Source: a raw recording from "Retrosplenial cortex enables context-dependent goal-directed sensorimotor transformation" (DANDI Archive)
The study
Thirsty head-fixed mice lick for water within 1 s of a 3 ms deflection of one whisker, rewarded only in one of two background noises (alternating every 20 trials); licking after a 10 ms tone is always rewarded. The authors ask how context changes cortical activity from sensation to movement.

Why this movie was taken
It is one of many sessions imaging the left dorsal cortex through cleared skull; nobody chose it for its content. Awake mouse RD057; GCaMP6f in layer 2/3 excitatory neurons (line inferred), brighter meaning more population calcium; no single cells resolved. One grey dF/F panel, minus each pixel's 25th percentile, -2.2% (black) to +4.7% (white). Anterior right, lateral up, midline along the bottom; top right corner outside the brain. 200 frames, 0-29.85 s, each averaging 15 raw frames (about 0.15 s); pixels 27.8 µm. Events: 2.9 s whisker, pink noise (unrewarded), lick ~3.5 s, no water; 9.8 s tone, brown noise (whisker-rewarded), lick ~10.1 s, water; 19.2 s no stimulus, no lick response. Other movements unlisted. Approximate positions (x from left, y from top, %): whisker S1 (36,42), S2 (34,26), auditory (26,18), tongue/jaw S1 (61,41), M1 (74,52), anterolateral motor (80,66), whisker M1/M2 (70,81), retrosplenial (43,90). Blood, movement and bleaching uncorrected here.

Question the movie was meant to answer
Does cortical brightness change around each trial and lick, where and when, and does it differ between trial types?

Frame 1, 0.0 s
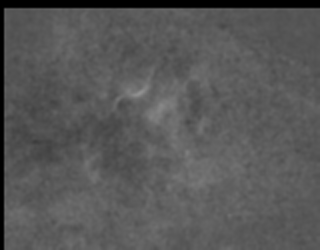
The left dorsal cortex of an awake, thirsty mouse is in a quiet state before the first trial. GCaMP6f in layer 2/3 excitatory neurons brightens when spikes let calcium in, so each patch reports the summed activity of many cells.

A whisker deflection normally travels through brainstem and thalamus to whisker S1, then on to S2 and whisker motor cortex within tens of milliseconds, so one 0.15 s frame can hold that whole relay. Licking additionally recruits tongue/jaw S1 and anterolateral motor cortex, through both motor commands and feedback from the moving mouth. The experiment tests whether background noise, which sets the whisker's value, changes this route from touch to licking.

For now most areas sit close to their 25th-percentile baseline, with no sensory or motor area standing out. Slightly raised calcium between whisker and tongue/jaw S1 probably reflects weak spontaneous activity in neighbouring body-map cortex, though blood volume could contribute. The thin, curved bright line near the whisker S1–S2 region has the form of a surface vessel, so it more likely marks a change in vessel diameter or slight brain movement than neuronal firing. The posterior cortex is marginally dimmer, so even at rest the areas are not uniform.

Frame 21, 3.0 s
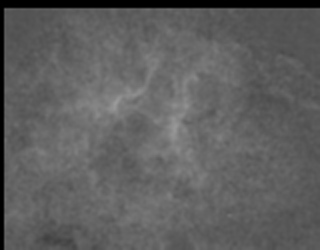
The cortex shows spontaneous, shifting activity before the whisker is touched, so the quiet first frame was only a lull. By 0.5 s, posterior cortex behind whisker S1 brightens, together with a small patch at the S1-S2 border. By 1.5 s the strongest signal lies in anterolateral cortex, lateral to tongue/jaw S1. Everything fades by 2.0 s, and at 2.5 s a band near the midline, bordering retrosplenial cortex, is bright while lateral cortex is dim. In awake mice, such waves often accompany whisking or facial movement. Paired edges along the brain margin at 1.5 s suggest brain motion, so movement probably contributed here.

About 0.1 s after the deflection, calcium steps up in whisker S1, S2 and the cortex just posterior to them, while limb, tongue/jaw and frontal motor areas change little and the medial band fades. Place and timing fit the start of a touch response. The step in whisker S1 (about 0.7% in one frame) slightly exceeds any before the touch, but the level reached, 1.5%, only matches the spontaneous peak at 0.5 s, so one trial cannot prove it. The vessel-lined signal between whisker and tongue/jaw S1 is not part of this response: it has been building since about 2.7 s, before the touch.

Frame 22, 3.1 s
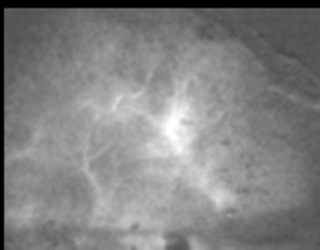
The cortex now shows a clear, widespread activation about 0.2 s after the whisker deflection and before the detected lick. Nearly all of the dorsal cortex brightens within one frame, well beyond the earlier spontaneous changes; the faint rise in whisker S1 and S2 at 3.0 s came first.

The strongest calcium signal lies anteromedial to whisker S1 and posteromedial to tongue/jaw S1, probably in forelimb S1. Whisker S1 and S2 are only moderately raised, and anterolateral motor cortex rises without a distinct peak. A narrow strip continues to a second bright spot at whisker M1/M2, but midline vessels and the far posteromedial margin light up in the same frame, so this spot is probably brain displacement more than firing.

In trained mice elsewhere, whisker touch first excites focal parts of whisker S1 and S2 (PMC8285666). A forelimb-centred burst is therefore more likely a paw, mouth or body movement that begins before the lick is detected, perhaps on top of touch signals; one trial cannot separate them. The speed and diffuse limb focus favour calcium over slower blood changes.

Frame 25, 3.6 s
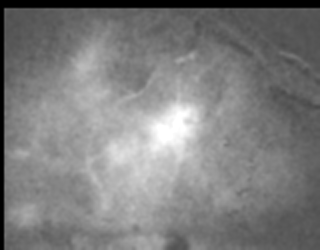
The activation peaks across the cortex before and around the lick at about 3.5 s, then falls sharply by 3.6 s. Probable forelimb S1 reaches the top of the display range at 3.3 s, its active zone reaching the edge of tongue/jaw S1. The whisker M1/M2 spot is also brightest then and fades by 3.6 s together with the midline vessels and the far posteromedial margin, so it still looks like brain displacement and is weak evidence for touch-evoked or whisking-related firing.

By 3.5 s activity has extended posteriorly from the limb area to a second focus medial to whisker S1, probably trunk S1 or neighbouring parietal cortex. Cortex near the auditory area and S2 is also raised. This spread suggests that body movement and its sensory feedback accompany the lick. Anterolateral motor cortex shows only a broad rise, with no separate lick-related peak.

The abrupt fall suits a brief burst and fast GCaMP6f decay, but shifting vessel and brain-edge outlines show motion contributes. By 3.6 s mainly the limb focus persists, with a weaker posterior one.

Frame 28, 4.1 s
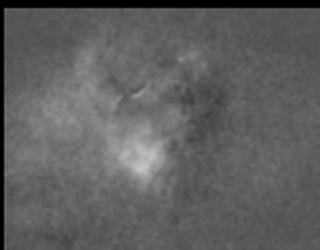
The cortex-wide burst ends over this half second, while activity within somatosensory cortex passes from the probable forelimb area to a more posteromedial one. Forelimb S1 is still the brightest area at 3.8 s but collapses over the next 0.3 s. At 3.9 s a compact patch medial and slightly anterior to whisker S1 brightens even as surrounding cortex dims, so it is newly driven rather than just the last area to decay. By the body map it is probably hindlimb or trunk S1, adjoining the posterior focus noted earlier, and a postural or limb movement after the unrewarded lick would explain it. The brain-edge outlines fade as it appears, so brain shift is a poor explanation.

By 4.1 s the patch is weakening, frontal motor areas are near baseline, and weak signal remains around auditory cortex, S2 and posterior to whisker S1. Cortex around tongue/jaw S1 falls to or slightly below baseline: blood inflow absorbing light after the burst, or reduced firing, could cause this; this recording cannot separate them.

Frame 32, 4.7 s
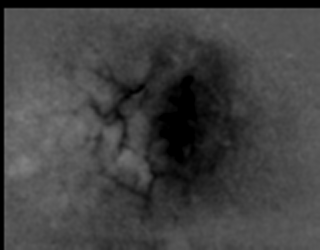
The cortex is now delivering its blood-flow response to the earlier burst. From 4.2 s a branching, tree-like dimming appears between whisker and tongue/jaw S1. It thickens by 4.5 s and merges by 4.7 s into a broad zone at the bottom of the display range, largely over probable forelimb S1, the area most active at 3.3 s. Surface vessels around whisker S1 and the posteromedial patch also darken. Active neurons and astrocytes are known to dilate arterioles within about a second, and the added haemoglobin absorbs excitation and GCaMP light. The vessel shape and 1-1.5 s lag now favour blood inflow over reduced firing for the dip noted at 4.1 s, although lower calcium may contribute.

The probable hindlimb/trunk patch rebrightens slightly at 4.3 s, so activity there outlasts the forelimb burst, then fades by 4.7 s as dark vessels outline it. Weak patches farther posterior may be new activity, possibly visual cortex. Calcium beneath the darkest zone cannot now be judged.

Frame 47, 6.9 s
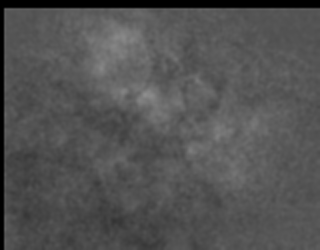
The blood-flow response peaks and clears, and spontaneous cortical activity becomes visible again. The darkening spreads across central cortex by 5.1 s, about 1.8 s after the calcium peak, covering probable forelimb S1 and reaching whisker and tongue/jaw S1. It contracts by 5.7 s as lateral tissue recovers first. At 6.2 s mainly the vessels stay dark, and they are nearly gone by 6.6 s. This rise and recovery over a few seconds matches functional hyperaemia known from other cortical imaging, strengthening the blood explanation. The lingering vessels may hold or drain the extra blood longest.

Activity then shifts with no listed stimulus or lick. At 6.6 s calcium is modestly raised in posteromedial cortex, near parietal and retrosplenial areas, and around M1. By 6.9 s the posterior signal has faded, while S2, cortex near the auditory area and the anterior edge of whisker S1 brighten. Changes this quick favour neuronal activity, probably linked to internal state or unlisted whisking, though uneven blood recovery may contribute.

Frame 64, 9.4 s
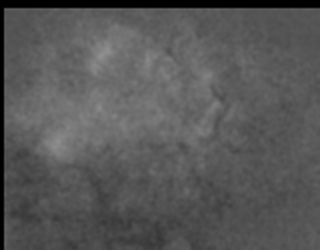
Spontaneous calcium activity keeps moving between sensory areas in the gap before the tone. At 7.4 s S2 is active, and a second patch rises posteromedial to whisker S1. By 7.8 s the strongest signal is farther posterior, probably in visual cortex, while S2 fades and cortex around tongue/jaw S1 rises. The posterior signal weakens by 8.1 s, returns at 8.6 s with some S2 activity, then fades again by 9.0 s. These smooth patches change within 0.3-0.5 s, which favours population firing over blood flow. They could reflect arousal fluctuations or travelling waves, as seen in other awake-mouse imaging; a visual input cannot be excluded.

By 9.4 s somatosensory and posterior cortex are modestly raised, with foci near the S2-auditory border and in posterior cortex. The noise changes from pink to brown between trials, but its switch time is unlisted, so a link is only a guess. Paired vessel edges beside tongue/jaw S1 suggest brain movement. Frontal motor areas show no distinct preparatory focus, but the tone will meet cortex that is already active.

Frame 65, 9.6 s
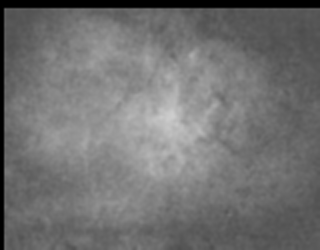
A new, widespread activation begins just before the listed tone at 9.8 s, so the cortex is driven from within or by unlisted movement rather than by that sound. Within about 0.2 s calcium rises over most of the dorsal cortex. It is strongest in probable forelimb S1, anteromedial to whisker S1, and extends medially toward hindlimb S1. S2 and posterior cortex stay raised, but their foci from 9.4 s now blend into the broader rise. The frontal edge rises least, and neither anterolateral motor cortex nor whisker M1/M2 forms a separate peak.

A paw or postural movement, perhaps with rising arousal, probably drives this. The speed favours calcium over blood flow, although small vessel-edge changes allow some brain motion.

The limb focus resembles the one at 3.1-3.3 s, now without whisker deflection or a listed lick. That strengthens the movement explanation for the earlier limb activity. The whisker M1/M2 spot and the bright midline vessels are absent together here, as expected if both came from a larger shift of the brain.

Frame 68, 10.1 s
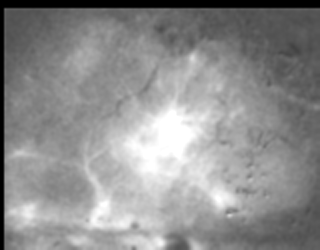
The cortex now shows two phases: a possible response to the tone, then a much larger movement-like burst as the mouse licks. The earlier limb activity intensifies toward hindlimb/trunk S1 at 9.8 s and is declining by 9.9 s. During that decline a modest focus persists over the auditory area and remains at 10.1 s. Its place and timing fit tone-evoked firing, although spontaneous activity nearby has been similar in size.

By 10.1 s, around the detected lick, forelimb S1 and its posteromedial neighbour reach the top of the display, so paws and body probably move with the lick. Anterolateral motor cortex and tongue/jaw S1 rise only broadly. The whisker M1/M2 spot returns in the same single frame as bright vessels near retrosplenial cortex, a bright far posteromedial margin and paired edges over frontal cortex. That combination shows strong brain displacement, so neither the M1/M2 spot nor the midline signal can be read as firing. It also appears here without a whisker deflection, so it is not specific to touch.

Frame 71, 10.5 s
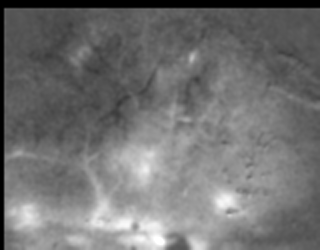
The limb burst collapses in sequence, as after the first lick: forelimb S1 fades first, while probable hindlimb/trunk S1 strengthens at 10.2 s, stands out as a compact patch at 10.4 s and is fading by 10.5 s. Repeating this order with a rewarded lick suggests a stereotyped body movement accompanying licking, not a response specific to whisker touch.

The whisker M1/M2 spot stays bright from 10.1 to 10.5 s, longer than after the first lick, but midline vessels and the far posteromedial margin keep pace with it. The brain is probably held in a displaced position while the mouth keeps moving; licking is among the strongest known drivers of brain movement (PMC12119086). In a mouse of the same dataset with calcium-insensitive GFP, the midline and medial frontal cortex also brightened at a lick. The spot is therefore not good evidence of sustained whisker-motor firing. Frontal cortex stays broadly raised, without a distinct anterolateral focus.

Whisker S1, S2 and cortex beside tongue/jaw S1 dim as branching vessels darken, so blood inflow is probably beginning again, about 0.9 s after activity rose at 9.6 s. The small auditory focus persists, rather long for a 10 ms tone alone; mouth or reward sounds might prolong it.

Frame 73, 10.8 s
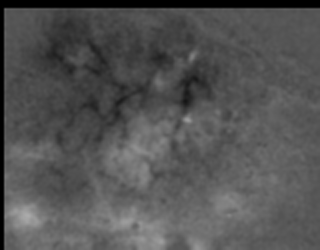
The cortex passes from the lick-related burst into its blood-flow response. By 10.7 s calcium has fallen sharply in probable hindlimb/trunk S1, and by 10.8 s only a weak patch there and a faint frontal one remain. If the mouse is still drinking, as rewarded mice usually do, this activity follows movement onset more than ongoing licking. The whisker M1/M2 spot, midline vessels and frontal edges fade together, so the brain is settling back; the smooth dimming of frontal cortex mixes this return with falling calcium.

Branching vessels around S2, whisker S1 and tongue/jaw S1 darken strongly, about 1.2 s after activity rose at 9.6 s. This repeats the earlier lag and supports blood inflow. Dark branches now also surround the auditory area, whose focus has sunk to about the level of nearby tissue; its residual contrast is no longer good evidence of sound-driven firing. A far posteromedial patch outlasts the limb areas, though it brightened with the midline vessels, so motion or vessels are its likelier source.

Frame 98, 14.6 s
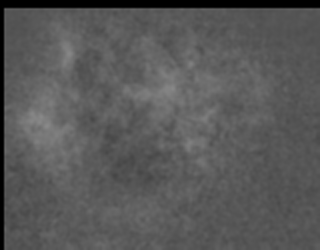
The blood-flow response peaks and clears after the rewarded lick, then activity and a second, smaller dip appear in one body area. Branching vessels over probable forelimb S1 saturate dark by 11.4 s, and the dimming is widest at 12.0 s, reaching whisker and tongue/jaw S1. That is about 1.8 s after the calcium peak, like the delay after the unrewarded lick, so reward is not needed for this response.

By 12.6 s only narrow vessels stay dark, while probable hindlimb/trunk S1 brightens until about 13.1 s, perhaps with a posture change; continuing blood recovery may exaggerate it. The same area is below baseline by 13.4 s and forms a smooth dark patch from 13.5 to 14.1 s. This switch takes only about 0.3-0.5 s, faster than the 0.9-1.2 s onset of vessel darkening after the licks, and no sharp vessels form inside the patch, so reduced firing is at least as likely as local blood inflow.

The far posteromedial patch persists to 12.0 s, then fades. By 14.6 s the hindlimb dip has nearly cleared, and weak spontaneous calcium rises in posterior cortex and between whisker and tongue/jaw S1. Frontal motor areas form no new focus.

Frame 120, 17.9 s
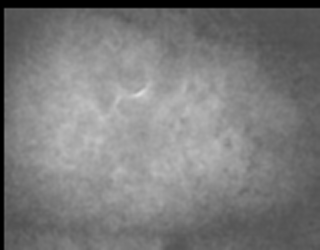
Between trials, without any listed stimulus or lick, the cortex passes through local events and then a broad activation. Whisker S1/S2 and probable hindlimb/trunk S1 brighten at 15.2 s and weaken by 15.6 s. At 15.9 s probable forelimb S1 and the border with hindlimb S1 activate, about half as strongly as at the licks, peaking by 16.05 s and lasting to 16.5 s. Midline vessels, the whisker M1/M2 spot and then brain-edge outlines shift at the same time, so an unlisted movement is likely. A patch near the auditory area accompanies it and is strongest at 16.9 s, with no listed tone.

By 16.8 s the limb zone is dark while M1 is raised, and it is darkest at 16.9 s, about 0.9 s after its peak, which fits local blood inflow or reduced firing. The wider posterior dimming at 16.8 s is less easily explained.

Whisker S1 rises by 17.2 s, and by 17.9 s nearly all sensory and parietal cortex is bright, while the frontal edge and midline rise less. With no dominant limb focus, this differs from the lick bursts and probably reflects a change in arousal. The bright vessel beside whisker S1 allows some vessel narrowing or brain shift, so reduced blood absorption may add to the calcium signal.

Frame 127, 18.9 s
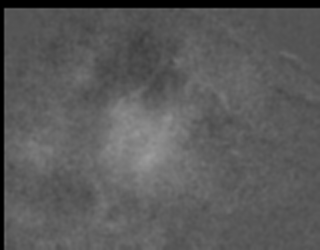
Without any listed stimulus or lick, the cortex breaks up from broad activation into one local somatosensory focus. While most areas stay raised, calcium strengthens at 18.0-18.3 s in posterior cortex, probably visual, and at 18.1-18.3 s beside tongue/jaw S1, so the activation becomes patchy before it ends. It then collapses across the cortex by 18.6 s, fitting a loss of shared excitatory drive, perhaps falling arousal, with fast GCaMP6f decay.

Probable hindlimb/trunk S1, reaching the medial edge of whisker S1, brightens by 18.8 s against falling surroundings and persists at 18.9 s, so it is newly driven. Brain-margin outlines shift from 18.6 s, so a postural movement is plausible; this area's late activation therefore does not require licking.

Cortex lateral to this patch, near S2, darkens within 1 s of the broad activation. Blood inflow could explain it, but without clear dark branches, reduced firing is equally possible. Frontal motor areas show no preparatory focus before the no-stimulus trial.

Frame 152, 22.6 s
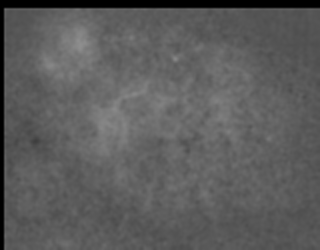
The cortex passes the no-stimulus time at 19.2 s without the limb burst seen around both licks. By 19.5 s the hindlimb/trunk focus has shrunk to a remnant and posterior cortex has dimmed broadly, then largely recovers by 20.1 s. Lower firing after the broad activation could explain this smooth dip; blood inflow is possible, though no dark vessels appear. The part of hindlimb/trunk S1 nearest whisker S1 is darkest at 19.7-19.8 s, about 1 s after its own activation, which fits delayed local blood inflow or reduced firing equally well.

Probable visual cortex brightens from 20.3 s, and at 20.7 s an area between whisker and tongue/jaw S1 is active separately, while hindlimb/trunk S1 dips again more weakly. A modest widespread rise follows, largest at 21.0 s in visual cortex and whisker S1 and still present at 21.5 s, when branching vessels are bright too, so falling blood volume probably adds to any calcium. From 22.2 s to 22.6 s cortex near the auditory area and the posterior edge of whisker S1 stand out. With no listed tone, this shows that auditory-area activity can arise spontaneously, further weakening the case for a tone response at 9.9-10.1 s.

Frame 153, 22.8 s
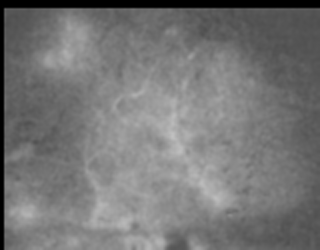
The cortex begins another widespread activation with no listed stimulus or lick. Within one 0.15 s frame, calcium rises through somatosensory, parietal and motor cortex, while the frontal edge and much of posterolateral cortex rise far less. Such speed is unlike the slower blood-volume changes and favours a shared excitatory drive, probably from whisking or body movement.

The auditory-area patch already present at 22.6 s strengthens, so it joins the wider event rather than being replaced by it. A bright, narrow strip runs from the cortex posterior to tongue/jaw S1 toward the whisker M1/M2 spot, whereas probable forelimb S1 shows no broad peak like those around the licks. The strip and spot appear in the same frame as bright midline vessels, the far posteromedial margin and a dark gap at the midline, the combination seen at both licks. They therefore mark a movement that displaced the brain, rather than firing in whisker motor cortex, and retrosplenial signals here are equally uncertain.

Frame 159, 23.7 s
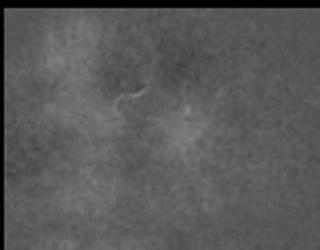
The broad activation condenses into somatosensory cortex, then fades. At 22.9 s calcium peaks in probable forelimb S1, with a second, weaker patch in the medial part of whisker S1 and a broad rise lateral to tongue/jaw S1, so paw, whisker and face movement probably contribute. The strip and whisker M1/M2 spot vanish within that frame, faster than GCaMP6f usually decays, while the limb signal grows; this separates brain displacement from the calcium response it accompanied.

Posterior, medial and frontal cortex dim by 23.1-23.3 s. Forelimb S1 outlasts whisker S1 and leaves a weak remnant at 23.7 s, with no switch to hindlimb/trunk S1 as after the licks, suggesting a different movement. The auditory-area patch persists to 23.6 s without a tone, so it probably has its own sustained drive.

By 23.7 s cortex around S2 and lateral to tongue/jaw S1 darkens, about 0.9 s after onset, possibly early blood inflow.

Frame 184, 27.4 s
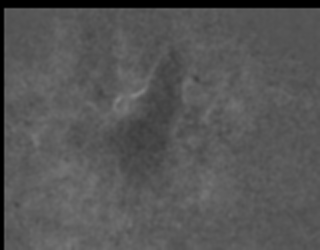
Spontaneous activity now alternates between somatosensory and posterior cortex, with no listed stimulus or lick. The auditory-area patch has gone by 24.3 s, when calcium is highest medial to whisker S1 and in posteromedial cortex while probable visual cortex is dim. The anterior edge of whisker S1, along a surface vessel, stays bright from about 24.2 to 25.2 s without S2. Tongue/jaw S1 then rises, strongest at 25.2 s, and by 25.5 s visual cortex is raised while probable hindlimb/trunk S1 is dark. Limb S1, mainly at the forelimb-hindlimb border, brightens from 26.0 to 26.6 s as posterior cortex darkens, and by 27.4 s the two have swapped again. Arousal or small movements probably shift drive between these areas; this is too brief to call a rhythm.

The dark wedge at 27.4 s, from hindlimb/trunk S1 to between whisker and tongue/jaw S1, has been forming since about 26.7-27.0 s, only about 0.5 s after the limb activation ended its peak. It lacks dark branches, so reduced firing is at least as likely as blood inflow. The possible early inflow at 23.7 s now looks doubtful: that lateral cortex was raised by 24.9 s, when post-lick blood dimming would have been near its widest. Frontal motor areas stay near baseline.

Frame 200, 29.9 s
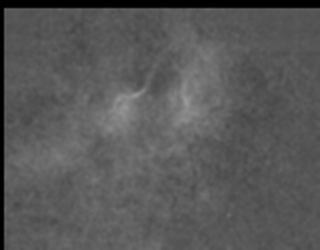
The cortex ends the recording with spontaneous activity passing from a broad rise to probable visual cortex, then back to somatosensory areas, without a listed stimulus or lick. By 27.9 s whisker S1, cortex around tongue/jaw S1 and parietal cortex brighten, and the dark wedge has nearly gone. Post-lick blood dimming cleared far more slowly, so that wedge now looks more like reduced firing, unless new calcium masks it. At 28.7 s probable visual cortex strongly activates, then fades by 29.4 s; a visual input or internal wave could drive it. Separate foci in whisker S1 and around tongue/jaw S1 by 29.9 s suggest whisker and face movement, though vessel changes contribute. Any blood peak after the visual event would come after the recording stops.

Overall, both licks coincided with limb S1 bursts and delayed blood inflow, while the whisker M1/M2 spot followed brain displacement. With one whisker and one tone trial, context effects cannot be separated from movement.

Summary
Layer 2/3 excitatory neurons relay touch, sound and movement signals across the dorsal cortex; GCaMP6f reports their summed firing, while local vessels respond more slowly. Spontaneous patches shifted between areas from 0.5 s. After the 2.9 s whisker deflection, calcium rose weakly in whisker S1, S2 and neighbouring posterior cortex at 3.0 s, then across most cortex by 3.1 s, peaking at 3.3-3.5 s around the lick in probable forelimb S1 and passing to hindlimb/trunk S1 at 3.9 s. Blood inflow probably darkened branching vessels and active cortex from 4.2 s, was widest near 5.1 s and nearly cleared by 6.6 s. A second burst began at 9.6 s, before the tone, peaked with the lick at 10.1-10.4 s, and was followed by similar dimming, widest at 12.0 s. Without listed events, a limb burst at 15.9-16.5 s, broad activations at 17.9 and 22.8 s and a hindlimb/trunk focus at 18.9 s followed, probably reflecting arousal or movement. Weak whisker S1 and tongue/jaw S1 foci remained at 29.9 s.

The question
The movie answers this partly. Cortical brightness clearly changes around both licks: limb S1 brightens at 3.1-3.9 s and 9.6-10.5 s, then central cortex darkens (4.7-5.1 s, 11.4-12.0 s). The no-stimulus trial, from 19.2 s, lacks this burst. The burst probably belongs to the movement more than the stimulus: in another session of this mouse a whisker deflection without a lick gave only a weaker, slower rise. A whisker M1/M2 spot also brightens, for longer after the rewarded lick, but it follows midline vessels and the far posteromedial margin frame by frame, so it mainly reports brain displacement and cannot be used to compare trials. The first rise precedes the lick, yet touch and movement cannot be separated; the second precedes the tone. Anterolateral motor cortex shows no distinct peak. One trial of each type cannot test context.

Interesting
First, probable forelimb S1 fades before hindlimb/trunk S1 around both licks (3.3-3.9 s, 9.8-10.4 s). The order recurred at two licks in another session of this mouse, but in another mouse both areas peaked together, so it may be this animal's habitual paw-then-posture movement. My confidence is moderate for the order and low for the cause, since hindlimb/trunk S1 also activates without licking (18.9 s). Body video, mapped limb areas and many lick-aligned trials would test it.

Second, dimming is widest about 1.8 s after each calcium peak, with or without water, suggesting blood inflow that follows activity rather than reward. I am fairly confident about blood because vessels darken, but less so about independence from reward or a fixed delay: in the other session, forelimb S1 was darkest only about 1.2-1.5 s after one peak. Haemoglobin-sensitive reflectance imaging with calcium, over rewarded and unrewarded licks, would test it.

Third, cortex near the auditory area is active at 16.9 s and 22.2-23.6 s without a listed tone, and visual cortex becomes the strongest area at 28.7 s. Internal state could drive sensory areas separately. My confidence is low; correcting for blood and motion, while recording sound, light, pupil and whiskers, would test it.

